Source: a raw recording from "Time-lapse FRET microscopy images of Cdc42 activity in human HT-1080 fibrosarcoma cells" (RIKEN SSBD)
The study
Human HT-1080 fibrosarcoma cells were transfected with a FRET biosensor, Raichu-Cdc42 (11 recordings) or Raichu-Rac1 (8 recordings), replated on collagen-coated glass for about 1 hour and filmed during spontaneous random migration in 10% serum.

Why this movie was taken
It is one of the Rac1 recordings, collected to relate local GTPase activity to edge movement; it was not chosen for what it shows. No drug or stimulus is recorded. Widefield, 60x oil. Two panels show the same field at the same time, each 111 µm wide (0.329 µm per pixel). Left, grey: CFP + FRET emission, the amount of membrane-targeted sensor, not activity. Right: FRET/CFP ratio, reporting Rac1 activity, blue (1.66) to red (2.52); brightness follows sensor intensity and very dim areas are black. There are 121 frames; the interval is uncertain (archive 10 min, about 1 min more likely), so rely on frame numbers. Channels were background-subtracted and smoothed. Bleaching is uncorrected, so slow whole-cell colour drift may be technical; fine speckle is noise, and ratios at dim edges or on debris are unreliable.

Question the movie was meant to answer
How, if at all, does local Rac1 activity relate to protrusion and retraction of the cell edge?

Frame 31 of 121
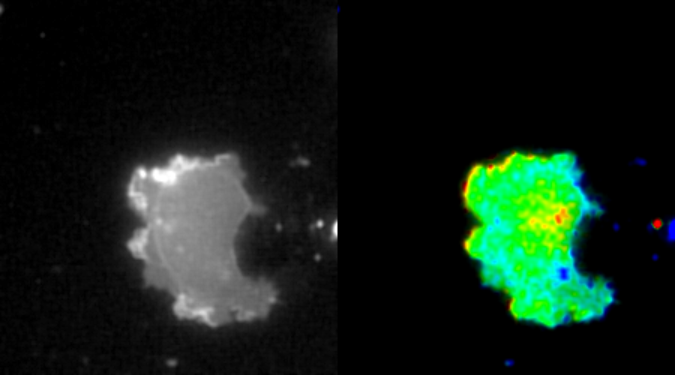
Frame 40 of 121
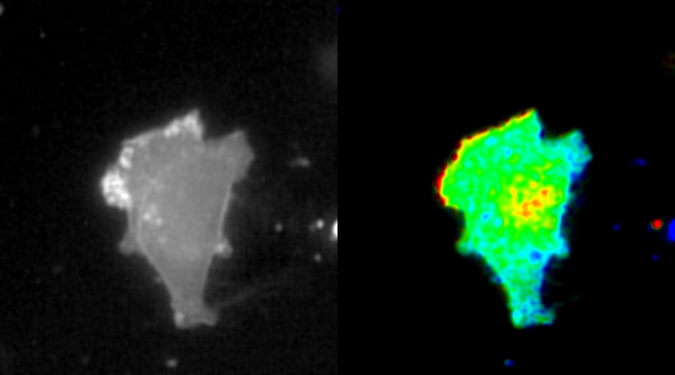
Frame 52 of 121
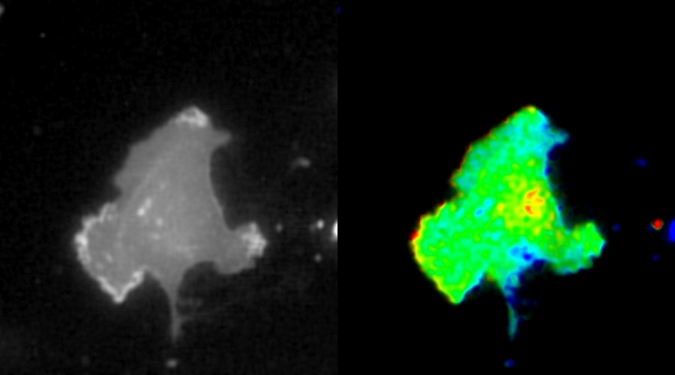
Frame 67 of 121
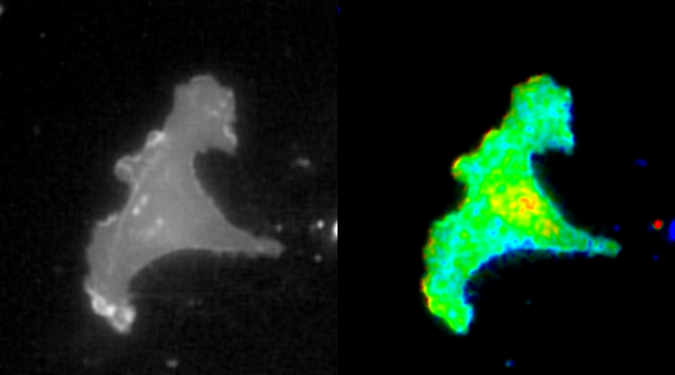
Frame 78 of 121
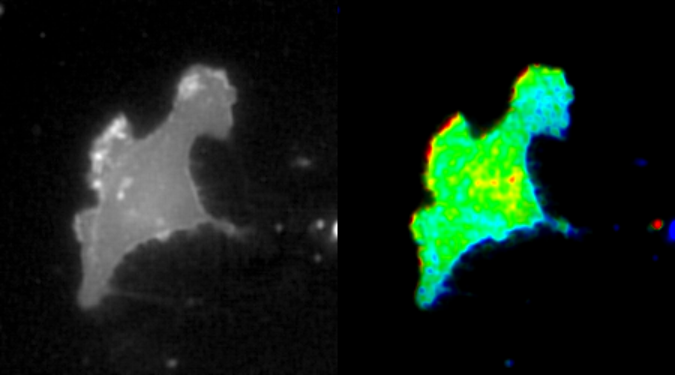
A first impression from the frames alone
Thinning tails repeatedly re-ruffle or swell at the tip, often with more Rac1 than the neck behind. Seen in frames: the thin rear arm at 21 carries a rounded bulb at 25 whose ratio exceeds that of its very low neck. The tapered tail has a small ruffled tip at 45, with a raised ratio beyond a lower neck. The opposite arm narrows by 67, then flares at its tip at 69 with a higher ratio than its neck. The lower arm has a bright swollen tip at 83-86, but without a clear Rac1 rise. The notes treat these separately; the recurrence is the new point. The tail and two arms later thin or withdraw, whereas the rear bulb first merges with the lower margin. Inference: a still-anchored tip may reactivate Rac1 through adhesion signalling (for example paxillin-GIT-PIX, known from other cells), or contraction may push cytoplasm into the tip while Rac1 rises secondarily.

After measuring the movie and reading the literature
Thinning cell arms sometimes re-spread at their tips
In this wandering cancer cell the tips of three of four cited thinning arms or tails did spread out again, but only one of the four had consistently more Rac1 activity at its tip than in the stalk behind, so this looks like ordinary Rac1-associated edge spreading rather than a special tail behaviour.

What could not be tested comes first: raw channels, adhesion, contractility and order in time were unavailable, and events were chosen by hand. The cause therefore stays open.

The claim joins four events in which a narrowing arm or tail flares at its tip, often with more Rac1 than its neck. Three of four hold in shape: the tail extends a small tip at 42-48, the opposite arm flares from 44 to 95 um2, and the lower arm swells from 41 to 110 um2. The rear arm does not: it fades while a new lobe grows beside its base, and its low neck is partly a bright, low-ratio round spot.

One of four holds in ratio. The two channels of this recording are offset by a sub-pixel amount, giving stationary northwest rims +0.18 and southeast rims -0.25, so rim colours could mislead any eye. After correction and intensity matching, only the tail tip consistently exceeds its neck, by 0.09 to 0.16; the flared arm averages a few hundredths and the lower arm nothing. Neighbouring patches of periphery differ by more than 0.12 in a tenth of cases, so even the tail rests on seven consecutive, dependent frames. Across all appendages in this movie tips beat necks in only 55% of frames, and one bulb is lower than its neck.

The tail difference appears as the end advances and goes as it first withdraws, with small dim-tail positives afterwards and a clipped baseline before. Two of three other movies give one example each, a cell02 tail and a cell04 arm, with little or no channel offset; cell07 gives none. Cell02 also has an arm that tapers as its tip ratio falls, and a tail that is raised for about ten frames, fades and snaps. So of four clearly raised tips, two became lobes and two later withdrew: a raised tip does not forecast survival.

The simplest explanation, about 65%, is ordinary Rac1-associated protrusion at an outlying end of the cell. Swelling with flat ratio in two events leaves room for contraction-driven filling. Neither mechanism was tested, and the statement covers only these events in three cells.

The matched source paper reports local Rac1-protrusion coupling around the edge without singling out tails in the passages read. The nearest paper opened, PMC2573959, describes in HT1080 cells with a Raichu-Rac1 sensor a lamellipodium forming after local retraction, and Rac1 falling before a large retraction. All that is left as new is the tip-versus-neck comparison.

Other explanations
1. Processing artefact (channel offset, dim edges, bright low-ratio spot). Accounts for most rim variance in the main movie and part of event A. The NW-SE asymmetry may also hold real biology, because the cell's front faces that way. B keeps its difference after correction and intensity matching, and cells 04 and 02 need little or no shift. About 15% for the whole ratio finding, given display-rebuilt data.

2. Contraction squeezes cytoplasm into the tip and swells it without Rac1 first. Fits C and D, 2 of 4 cited events. Against, by eye only: B, the cell04 arm and the C tip have sensor-bright uneven margins rather than smooth blebs; in cell04 and the cell02 tail the tip is already raised before most of the widening. Untested: no volume or myosin data. About 15% as main cause.

3. Adhesion-driven Rac1 specific to an anchored tip (paxillin-GIT-PIX). No adhesion channel, so untestable. PMC6930425 found no rear signal in control cells. About 5%.

4. Dim-background ratio bias. Intensity matching leaves B and the cell02 tail nearly unchanged; automatic cell04 track 0.169, matched 0.125. Low as sole cause, not excluded in the dim late tail.

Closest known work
Nearest, opened by keyword: PMC2573959. HT1080, Raichu-Rac1 (pRaichu-1011x), 1-min frames. Same: a large lamellipodium formed after local edge retraction (retraction-extension pattern), protrusion coincided with raised Rac1, and a large retraction was preceded by a local fall in Rac1; tension-dependent Rho signalling is suggested. Left as new: only the tip-versus-neck comparison on thinning appendages, in a few events.

PMC4669460 (opened): same cell type and sensor, probable source; local Rac1-protrusion coupling all round the edge; tails not singled out.

PMC8942371 (opened by keyword): Rac1-GTP rises around protrusion onset and peaks at maximal retraction velocity; edge-sector statistics on gels, no appendage tips. The retraction peak differs from the falling tip ratios seen here.

PMC7380942 (opened by keyword): model and RhoA sensor; low Rac1 and high RhoA at the rear until GTPase waves arrive; multipolar Rac1 after ROCK inhibition. Tip re-spreading not shown in passages read.

PMC6930425 (opened by keyword): paxillin-GIT1-PIX activates Rac at the leading edge; no rear signal in control cells; fixed cells.

PMC10881163 (opened by keyword): Cdc42, not Rac1, absent from fibroblast retracting tails.

PMC4766498: abstract only; Rac1 in induced protrusion/retraction.

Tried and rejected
Reading rim colours directly: rejected because of the channel shift. Treating event A as a swelling tip: rejected. Automatic survey: found C, D, the tail and positive tracks in cells 02 and 04, but in main also caught early lobes or debris near the right border (f1-8, -0.21 to -0.35), which pull the main mean to -0.052; without selection it does not support the claim in main. Survey percentages in cell02 (96% of 24 frames) and cell04 (93% of 14) come from only 3 tracks and 1 track. Lead/lag for the tail: simultaneous within one frame. Tip-fate forecast: 2 of 4, rejected as stated. Window clipping: main tail neck 38-41, cell02 arm 60-66. Intensity matching was not done in the hand-placed cell04 series. The null was measured only in the main movie.

